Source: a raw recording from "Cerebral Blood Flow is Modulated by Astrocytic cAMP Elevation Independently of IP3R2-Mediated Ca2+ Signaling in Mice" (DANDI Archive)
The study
Astrocytes wrap the brain's blood vessels. The authors ask whether raising cAMP in mouse cortical astrocytes changes vessel diameter, and whether that needs calcium release through IP3 receptor type 2. AAV-delivered bPAC, a bacterial enzyme, makes cAMP in astrocytes under blue light.

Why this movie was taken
It is one of many recordings, not chosen for what it shows and possibly uneventful; others include control mice, IP3R2 knockouts, and startle or whisker stimulation. Here an awake male C57BL/6j bPAC mouse, about 10 weeks old, is imaged over somatosensory cortex from above with a one-photon macroscope. Left: fluorescence of a red astrocyte calcium indicator (brighter when calcium rises); vessels are dark and single cells are not resolved. Right: smoothed change in raw brightness from the first 14 s (mid-grey none, white brighter, black dimmer; black to white -41.8% to +41.8%). Blue light is on from 14.2 to 15.2 s; the even flash then is light leaking into the camera. The clip is an excerpt, 0 to 89.4 s, 150 frames, 0.6 s apart, each averaging 3 raw frames. Left contrast is fixed, gamma 0.7. Motion and bleaching are uncorrected; blood volume, movement and bleaching also change brightness. Scale not recorded; view may be rotated or mirrored.

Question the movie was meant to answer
Does astrocyte calcium signal, or the appearance of the vessels, change after the blue-light pulse, and if so when and where?

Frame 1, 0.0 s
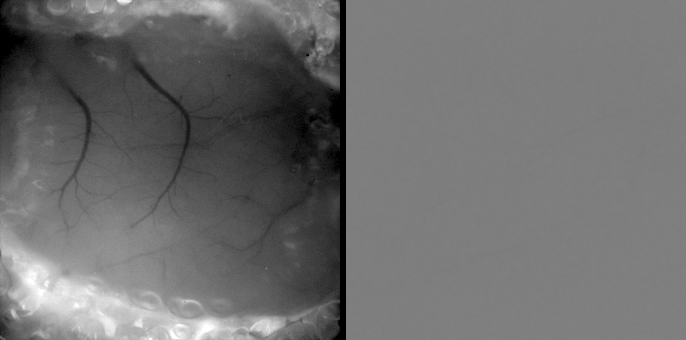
The astrocytes of this awake mouse's somatosensory cortex are at rest, before any light-driven cAMP. Astrocytes tile the cortex and press endfeet against its vessels, where they can sense neuromodulators and release signals that act on vascular muscle. In other work, much of their somatic calcium rise comes from Gq-coupled receptors, which make IP3 and open IP3R2 on the endoplasmic reticulum. Here bPAC will bypass receptors and make cAMP directly, testing whether that messenger can raise calcium and change vessel calibre. This mouse is not described as a knockout, so IP3R2 should be available.

The indicator's glow is pooled from many astrocytes, so only population signals can be read. Haemoglobin absorbs light, so the surface vessels stand out as dark trees: two thick trunks taper into fine branches, while thinner, fainter vessels cross between them and toward the window edge. The thick trunks are probably veins and some thinner vessels arteries, but flow is not visible. Brightness differs across the cortex, probably from uneven expression or illumination rather than calcium.

The change map is almost uniform, so population calcium is near its baseline average. Very faint darker lines along some thin vessels suggest a slight difference in blood volume or position.

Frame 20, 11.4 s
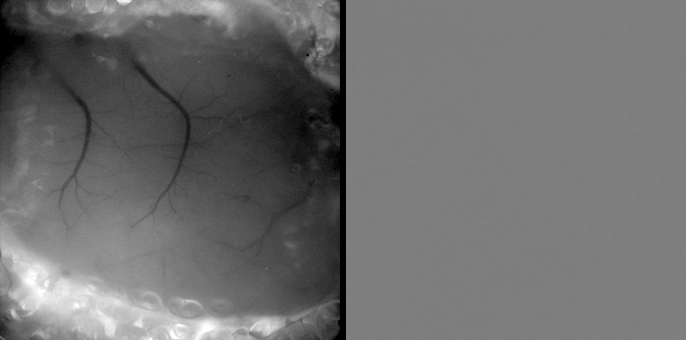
The astrocyte population stays at rest through the last seconds before the blue light. The indicator's brightness rises very slightly across the whole cortex around 3.6 to 6.0 s and settles back by 7.8 s, leaving the map uniform again at 11.4 s. A change this small and even, with no starting point or spread, is not good evidence of a calcium event. A spontaneous surge, which in other work often follows arousal or locomotion through noradrenaline, would probably be larger.

The two thick trunks are faintly lighter than the surrounding tissue at 3.6 s and faintly darker at 7.8 s, while their visible width holds. This is probably a small drift in blood content or oxygenation, as resting vessels show in awake mice, though slight brain movement could do the same. The faint lines along thin vessels noted at 0.0 s have gone, so they too were part of this resting variation. Any response to cAMP must exceed it.

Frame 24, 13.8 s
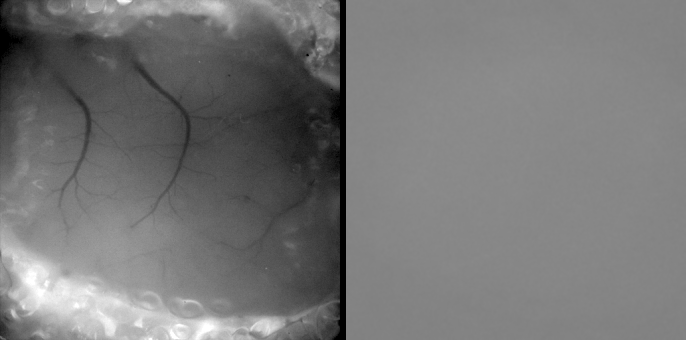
The astrocytes are still at their resting calcium level as the baseline ends. Their pooled brightness drifts up by a very small amount across the whole cortex and is about 3% above its average at 13.8 s. The rise has no focus and no spreading front, and it is about as small as the earlier resting fluctuation. The blue light has not visibly arrived: the rim beyond the dark window edge, which any leaked light should reach, does not brighten in this frame. The drift is therefore resting variation in calcium, blood or position, and I would not read it as a response to cAMP.

The two thick trunks lighten faintly at 12.0 and 12.6 s, most clearly in the larger one near its wide end, and have lost this by 13.2 s, with no visible change in width. The brain also shifts very slightly sideways at 12.6 to 13.2 s, so this reversal within about a second probably mixes movement with a brief change in blood content, perhaps linked to breathing or a small body movement, rather than sustained dilation or constriction. It repeats the resting variation seen earlier.

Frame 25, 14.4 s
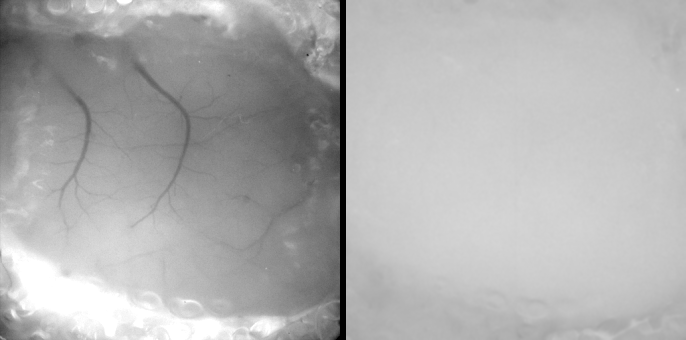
Blue light now reaches the cortex, so bPAC in the astrocytes should be starting to turn ATP into cAMP, bypassing their receptors. The indicator does not report cAMP, so this step is inferred. The whole window brightens by roughly a quarter within one frame, with no focus or front. Release through IP3R2 would more likely build over seconds and differ between regions, so this step is the flash and says nothing about calcium.

The vessels barely show in the change map, so the added light scales roughly with tissue brightness. That may mean the blue light also excites the indicator, rather than only adding a flat glow. Some red indicators also brighten briefly after blue light, so the first seconds afterwards need caution.

The two thick trunks and their branches keep their visible width and course. Vascular muscle would probably need longer to respond, so this is still the pre-response state.

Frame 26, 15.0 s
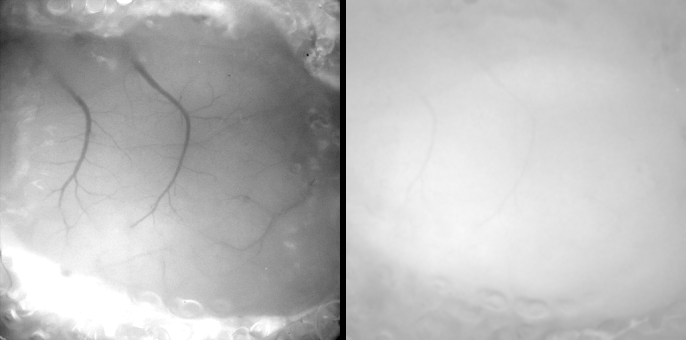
The astrocytes are probably already raising their calcium while the blue light is ending. The cortex brightens further, from roughly a quarter to more than a third above baseline around and below the lower branches of the two thick trunks, but by only two or three points toward the window edge. Leaked light cannot supply this step: the pulse stops within this frame, and the rim beyond the dark window edge already dims slightly. In a control mouse given the same pulse, the whole view is dimming by now, so growth here points to a response that needs bPAC, although that is one control animal.

Such speed is possible. In cultured neurons, a channel opened by bPAC's cAMP peaks about 1.2 s after a brief flash [PMC8522238], and PKA strengthens calcium release through IP3R2 in other cells [PMC5471599]. The movie does not show which route the astrocytes use.

The trunks and larger branches now show as faint dark lines in the change map, as expected if astrocyte-filled tissue brightens more than blood, which carries no indicator. Their visible width holds, so I would not read this as dilation. A calcium signal should outlast the light.

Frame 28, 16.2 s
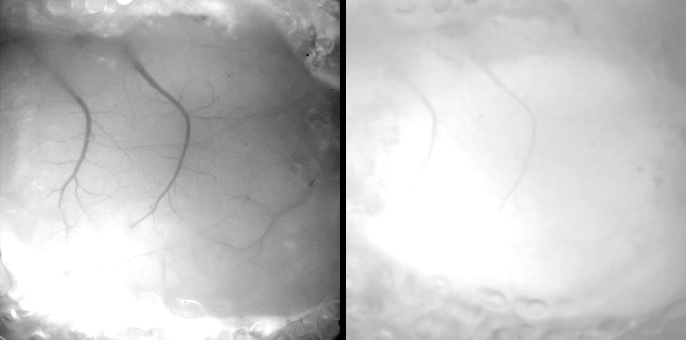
The astrocytes are now raising their calcium as a population: the indicator keeps brightening through 15.6 and 16.2 s, after the blue light has ended. The end of the light is itself visible, because the rim beyond the dark window edge falls from about 14% to 6% above baseline at 15.6 s and the nearby cortex dips by about 2 points. Elsewhere the indicator's gain more than replaces the lost light. In a control mouse given the same pulse, brightness is back to its pre-light level by 15.6 s, so neither leaked light nor blue-excited indicator readily explains what remains here. Calcium is the likely source. cAMP made by bPAC may be acting through PKA or directly on IP3 receptors, both of which promote calcium release in other cells [PMC5471599], but the movie cannot identify the route.

The gain is strongest in the cortex around and below the lower branches of the two trunks, reaching about 45% above baseline at 16.2 s, beyond the map's ceiling. The rest of the cortex rises too, by about a quarter at its dimmer edge, so this looks like uneven amplification, perhaps from expression, light dose or fixed background glow, rather than a travelling wave.

The trunks stand out more darkly in the map because tissue gains more than blood; their visible width holds.

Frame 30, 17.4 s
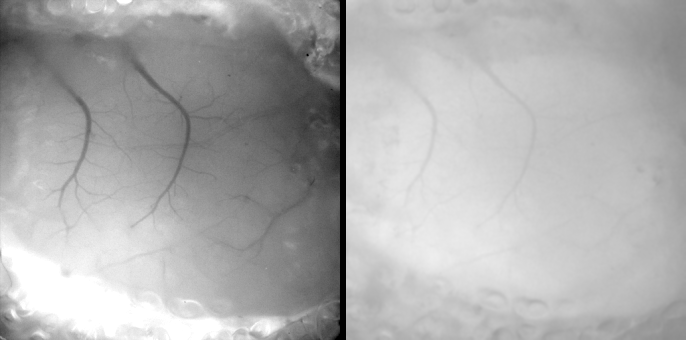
The astrocytes' pooled signal is now falling quickly across the whole cortex. The map drops below its ceiling almost everywhere by 16.8 s, and by 17.4 s most tissue is roughly a fifth to a third above baseline, still highest around and below the lower trunk branches, with no retreating front. Calcium pumped back into the endoplasmic reticulum and out of the cells could produce this, with growing absorption by blood perhaps adding to it. Photoactivated indicator is a poor explanation: in a red indicator that shows the effect, its half-life is under one second [PMC3586699], whereas this signal was still growing a second after light-off. The control mouse also shows no such tail. A rise and fall within a few seconds does not rule out cAMP, because bPAC raises cAMP within about a second in other cells [PMC8522238].

The trunks keep their visible width. Finer branches and crossing vessels now appear as faint dark lines in the map, partly because clipping has cleared. A small rise in blood volume is possible, but dilation is not shown.

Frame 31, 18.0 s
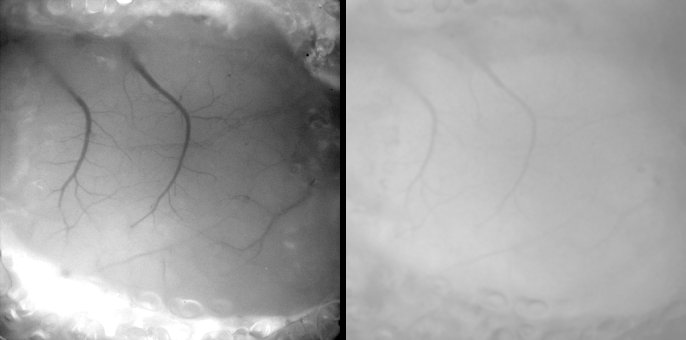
The astrocytes' pooled signal keeps falling across the whole cortex, from about a quarter to a fifth above baseline between the trunks and from a third to a quarter near the lower branches, still without a front. Calcium clearance is the likely main cause, and growing blood absorption could add to it.

The vessels now give a more useful clue. The thin vessel between the upper parts of the two trunks, the branch crossing below the smaller trunk, and the long one crossing the lower cortex all become sharper dark lines in the map, even as the surrounding tissue loses its gain. The trunks do not deepen. If the thin vessels stood out only because tissue brightened more than blood, they should fade with it, and clipping cleared before this step. The brain hardly shifts here, so movement is a weak explanation. These vessels, possibly arteries, are therefore probably holding more blood for a moment, about two seconds after the calcium peak. In two other recordings of this mouse, the long lower vessel likewise is darkest after the tissue has peaked. Brief dilation would fit, but vessels this thin are too narrow here to measure, and a focus change could also sharpen them. The thick trunks keep their visible width.

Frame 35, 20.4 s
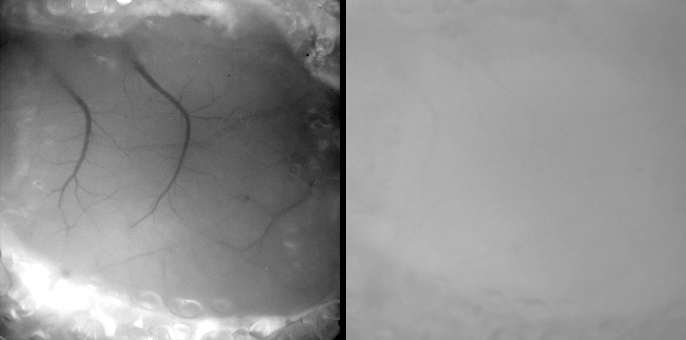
The astrocytes' pooled signal is still settling toward rest, but more slowly than before. It falls from about a fifth above baseline to roughly a sixth by 18.6 s, edges up at 19.2 s, then drops to a little over a tenth by 20.4 s. About five seconds after the light, some signal remains across the cortex, more toward the lower edge. A calcium tail could persist while cAMP is being degraded; in cultured neurons the response to bPAC's cAMP takes about ten seconds to halve [PMC8522238]. Photoactivated indicator fits poorly, because the control mouse keeps no such tail. The rim also stays bright, probably in part from light scattered out of the cortex.

The vessels do not hold their darkening. The trunk lines weaken, and the crossing vessels almost vanish from the map by 19.2 s, with only faint traces afterwards. Their fading coincides with the small upturn in tissue brightness, as expected if blood absorption eases. The extra blood suggested at 18.0 s was therefore a pulse of about two seconds, and any dilation behind it was equally brief. The trunks keep their visible width, so no sustained change in calibre is evident.

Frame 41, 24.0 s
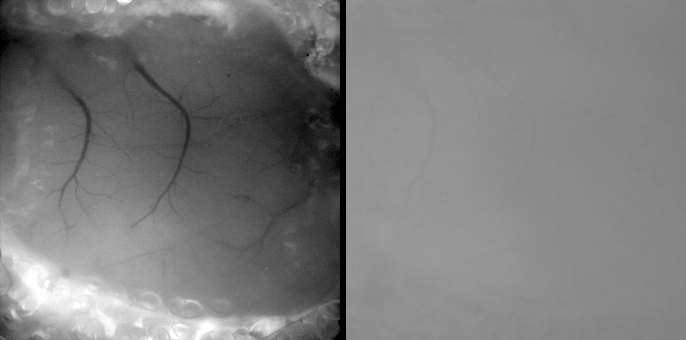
The astrocytes' pooled signal does not decay smoothly. It holds at a little over a tenth above baseline, edges up across the cortex around 22.2 s, then falls to roughly a twentieth by 24.0 s, with the steepest loss after 22.8 s. Photoactivated indicator relaxing on its own should only fade, so the pause suggests something else adds to the tail. Fluctuating calcium, while cAMP is still being degraded, is one possibility. However, the upturn is about as small as the resting fluctuations, and the rim dims along with the cortex in the final drop, so movement, blood absorption or illumination could also contribute. No delayed, focal calcium rise is visible nearly nine seconds after the pulse.

The two trunks show as faint dark lines in the map at 21.0 s, vanish by 22.2 s and return at 24.0 s. Their visible width holds, so this probably reflects brief shifts in blood content or brain position rather than cAMP-driven dilation. The return at 24.0 s matters only if it lasts.

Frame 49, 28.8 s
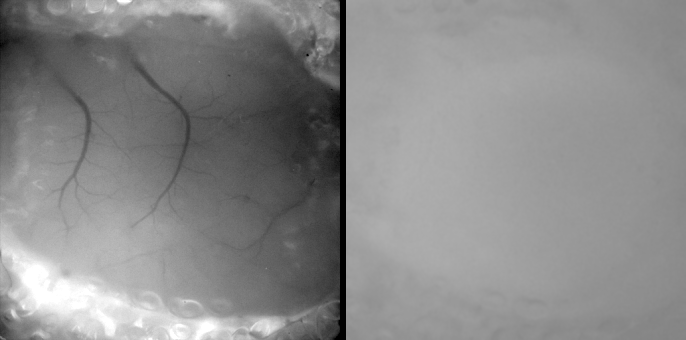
The astrocytes' pooled signal rebounds instead of finishing its decay. It bottoms a few percent above baseline at 24.6 s, rises by 25.8 s, slips slightly to 27.0 s, then climbs to a little over a tenth by 28.8 s. The last step spans the whole cortex, slightly larger around the two trunks, and the lower rim gains about half as much, so it is unlikely to be lamp drift alone. Relaxing photoactivated indicator should not climb again more than ten seconds after the pulse. A delayed calcium rise, perhaps cAMP acting through IP3R2, is therefore plausible, as is a spontaneous surge with arousal. The control mouse, which lacks bPAC, shows swings at least this large even before its light, so the rebound need not depend on cAMP.

The vessels complicate this. The trunk lines are dark at 24.6 s, turn faintly lighter than the tissue at 25.8 to 26.4 s, and match it at 28.8 s. A pure indicator gain in tissue should make them stand out more darkly, so less blood or deoxyhaemoglobin probably contributes, although scattered light or slight movement could hide them too. No clear width change shows constriction or dilation.

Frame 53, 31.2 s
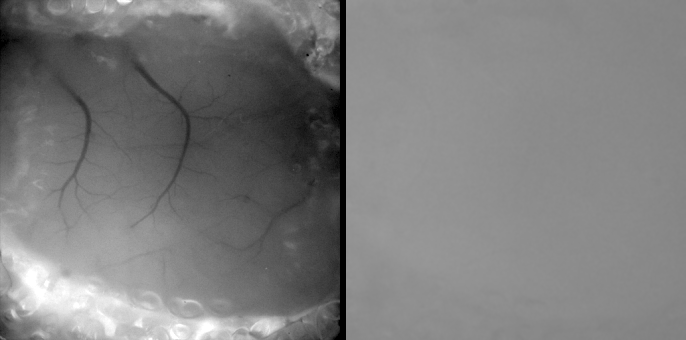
The astrocytes do not sustain the rebound that began near 27 s. Their pooled signal edges up to a broad crest at 29.4 to 30.0 s, a little over a tenth above baseline, then drops across the whole cortex to roughly a twentieth by 31.2 s. The cortex loses more than the rim, so the map becomes nearly uniform again and the extra signal did come mainly from the brain. A brief calcium surge, from lingering cAMP or from arousal, could do this. However, losing half the signal in about a second is quick for a whole astrocyte population, so the delayed cAMP response suggested at 28.8 s now looks less likely.

Blood probably contributes: both trunks appear as faint lighter lines in the map at 30.0 and 30.6 s and have almost gone by 31.2 s. They may briefly carry less deoxyhaemoglobin or less blood, as after a passing rise in flow, though similar lightening occurred before the pulse and slight movement could mimic it. Their visible width holds.

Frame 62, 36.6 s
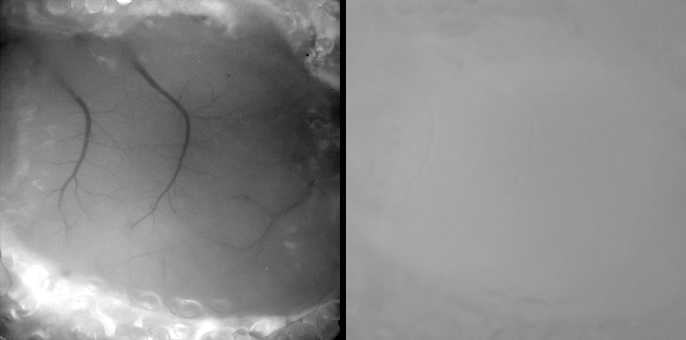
The astrocytes' pooled signal nearly reaches baseline, a few percent above it at 32.4 s, and then climbs again to a little over a tenth by 36.6 s. The fastest part falls between 33.0 and 34.8 s. The cortex gains more than the rim and no front crosses it. A calcium rise is possible, but starting from near baseline about 17 s after the pulse, it does not look like the tail of the light response.

Crests near 22, 30 and now 36.6 s or later suggest a slow rhythm. In awake cortex, vasomotion and arousal both fluctuate near this pace. Fine crossing vessels look clear at 32.4 s and fainter as the signal climbs, so reduced blood absorption probably contributes, though a focus shift could also blur them.

Both trunks become faint lighter lines by 34.8 s. By 36.6 s, the smaller one pairs light and dark edges, which fits slight sideways movement better than constriction; neither trunk clearly changes width.

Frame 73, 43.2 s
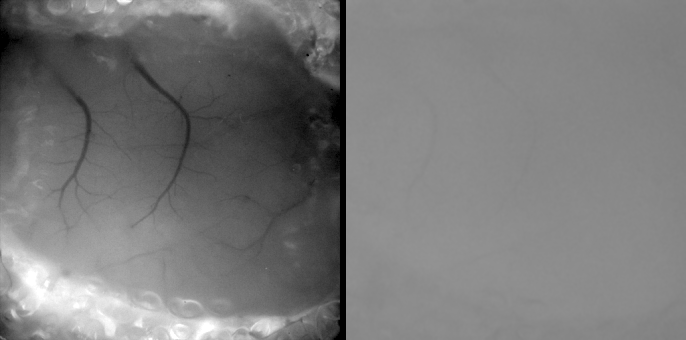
The astrocytes' pooled signal reaches a broad third crest and then collapses. It creeps up from 36.6 s to roughly a seventh above baseline at 39.0 to 40.8 s, eases by 42.0 s, and falls to a few percent by 43.2 s, fastest in the last second or so. The cortex gains and loses more than the rim, with no focus or front. So the crest I placed at "36.6 s or later" came near 40 s, ten seconds after the previous one, which fits a loose, recurring fluctuation better than a delayed cAMP response.

The trunks' faint light lines vanish by the crest, and dark lines appear at 42.0 s and remain at 43.2 s. Falling calcium alone should weaken such lines, so blood refilling the vessels or losing oxygen probably contributes to the dimming, as perhaps at 24.0 s. Fine crossing vessels also look clearer again, though a focus shift could do that. Trunk width does not clearly change.

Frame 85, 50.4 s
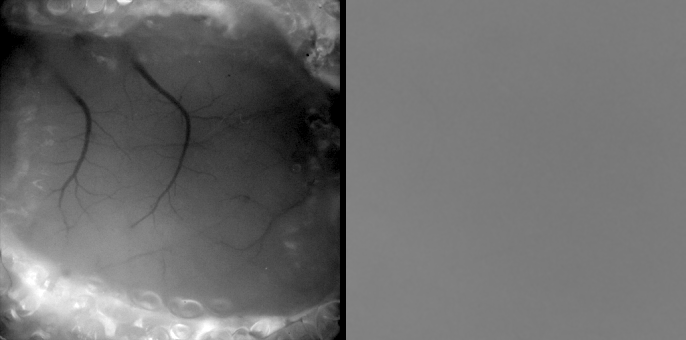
The astrocyte population has now returned to its resting calcium level. The pooled signal slides from a few percent above the pre-light average at 43.2 s to about baseline by 48.0 s, lifts very slightly at 49.2 s, and sits at or just below baseline at 50.4 s. The fall is gradual and spans the whole cortex, with no focus or front. About 35 s after the pulse, no light-driven gain remains. The slight deficit, a little clearer away from the trunks toward the dark window edge, could be bleaching or more blood absorption as easily as lower calcium.

The crests near 22, 30 and 40 s led me to suggest a slow rhythm, but no comparable crest appears near 50 s, so irregular fluctuation is the better description.

The trunks' dark lines fade by 44.4 s, then flicker faintly between darker and lighter, which suggests small movements or pulses in blood content. The refilling suggested at 43.2 s did not last, and visible width holds, so no sustained dilation or constriction is evident.

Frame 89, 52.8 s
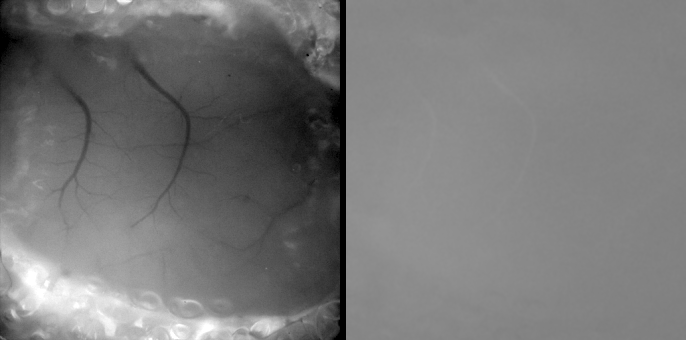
The astrocytes' pooled signal begins another small rise, but part of it is probably blood rather than calcium. The cortex dips just below its pre-light average at 51.0 s, is level again by 51.6 s, then climbs to a few percent above it by 52.8 s. The gain is spread across the whole cortex, slightly larger toward the lower edge beside the smaller trunk, with no focus or front. Some 37 s after the pulse and starting from baseline, it is not a continuation of the light response.

The trunks change in step: the smaller one is faintly dark at 51.0 s, has almost gone by 51.6 s, and both are faintly light at 52.2 and 52.8 s. Indicator gain in tissue alone should make them relatively darker, so they probably hold less blood or less deoxyhaemoglobin, although slight movement could mimic this. Less absorption would also brighten the cortex around them. The trunks' visible width holds, so calibre change is not shown.

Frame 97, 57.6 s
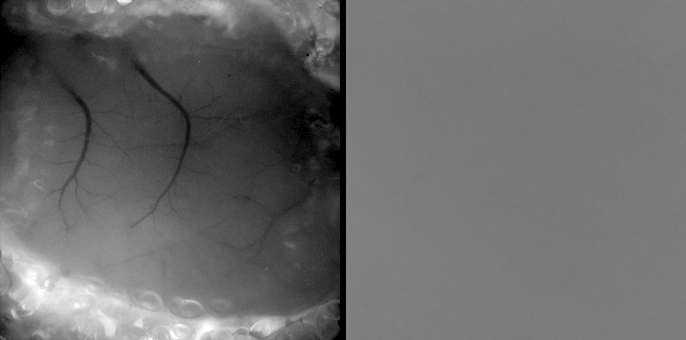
The astrocytes' pooled signal completes another small, short-lived swell and returns to rest. It crests at roughly a twentieth above the pre-light average around 53.4 to 54.6 s, eases through 55.8 s, then drops fastest to about baseline by 57.0 s and just below it at 57.6 s. The whole cortex takes part, gaining more than the lower rim, with no focus or front. This crest is weaker than the one near 40 s and comes about 14 s after it, which supports irregular fluctuation over a fixed rhythm or a delayed cAMP response.

Blood again probably contributes. The trunks' faint light lines fade during the crest and are gone by 55.8 s, and the smaller trunk shows only a trace of darkening at 57.6 s, as fine crossing vessels look clearer. Blood refilling or losing oxygen would produce this while dimming the cortex, much as near 43 s, though a focus shift could also sharpen vessels. Trunk width does not clearly change.

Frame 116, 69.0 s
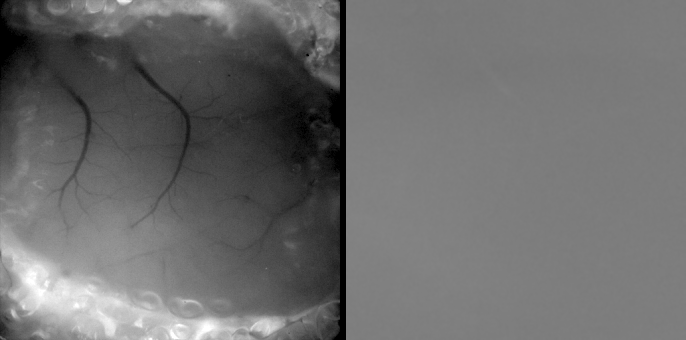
The astrocyte population stays near its resting calcium level, with a shallow dip, a recovery and one very small swell. The pooled signal slips from just below the pre-light average to a few percent below it by 59.4 s, is lowest near 60 s, and returns to about baseline by 65.4 s. It then lifts to about 2% above baseline at 67.8 to 68.4 s and is level again at 69.0 s. The whole cortex shares each change, with no focus or front. Because the signal recovers, bleaching alone cannot explain the dip. More than 50 s after the pulse, no light-driven calcium gain is evident.

Both trunks show as faint lighter lines at 61.2 s, while the tissue is low. Tissue indicator losing brightness relative to blood could produce this, as could less blood in the trunks, so this dip is less clearly a blood effect than the one at 57.6 s. The lightening persists, most steadily in the larger trunk, and strengthens in both as the tissue swells at 68.4 s. Tissue gain alone should do the opposite, so less blood or deoxyhaemoglobin, or slight movement, probably contributes there. Visible width holds in both trunks, so neither dilation nor constriction is shown.

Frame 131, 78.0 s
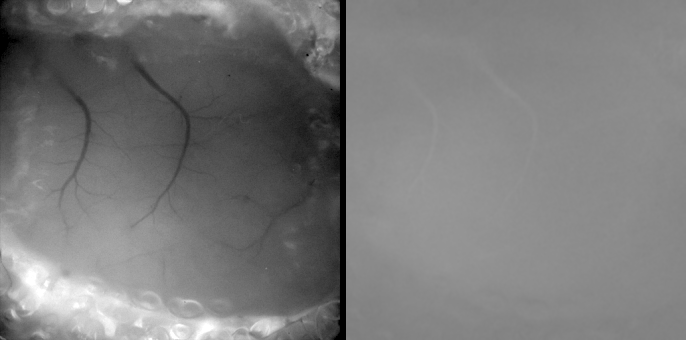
The cortex goes through two more weak swells with a double dip between them, and blood probably accounts for much of both. The pooled astrocyte signal rises to nearly 4% above its pre-light average at 71.4 s, eases by 72.0 s, and drops to a twentieth below it by 73.8 s. It recovers partway by 75.0 s, sags again to about 3% below at 76.2 s, then climbs fast to roughly a twentieth above at 78.0 s. Each change spans the cortex, with more gain there than at the lower rim and no focus or front.

Both trunks lighten with the first swell and lose this as the tissue dims. They lighten again by 75.0 s, while the tissue is still below baseline, and are still light at 78.0 s, when fine crossing vessels look fainter. Indicator gain in tissue would do the opposite, so less blood or deoxyhaemoglobin probably comes first and lets more light out, although slight movement or defocus could contribute. Calcium may add to it, but more than 60 s after the pulse this resembles the earlier irregular fluctuations. Visible trunk width holds.

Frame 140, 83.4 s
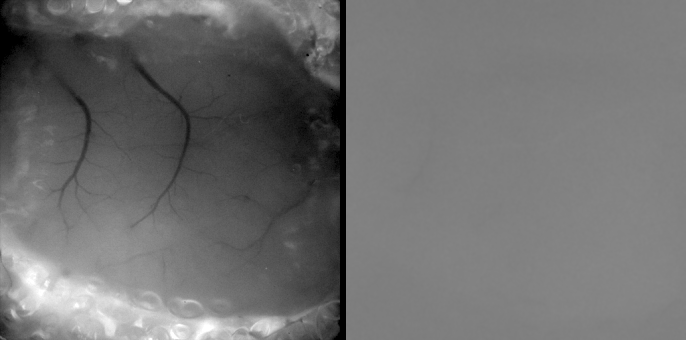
The cortex carries the swell that began before 78.0 s to a short plateau, then loses it quickly. The pooled astrocyte signal reaches about 6% above its pre-light average by 78.6 s, stays at roughly 6 to 8% until 81.6 s, falls to about 2% by 82.8 s and is near baseline at 83.4 s. The cortex gains more than the lower rim, with no focus or front. Its rise, from below baseline in about two seconds, was as abrupt as its fall, unlike the slow climb to the 40 s crest. All parts of the cortex change together within a frame, which fits a shared influence such as arousal, blood or movement better than calcium spreading between astrocytes. More than a minute after the pulse, this is not a cAMP response that the movie can show.

Blood probably drives part of the fall: the smaller trunk turns from faintly light at 81.6 s to faintly dark at 82.8 s, and fine vessels look clearer, as if refilling or losing oxygen. Before that, paired light and dark trunk edges around 79.2 to 80.4 s indicate slight brain movement, so the trunk lightening read as blood at 78.0 s may be partly displacement. Trunk width does not clearly change.

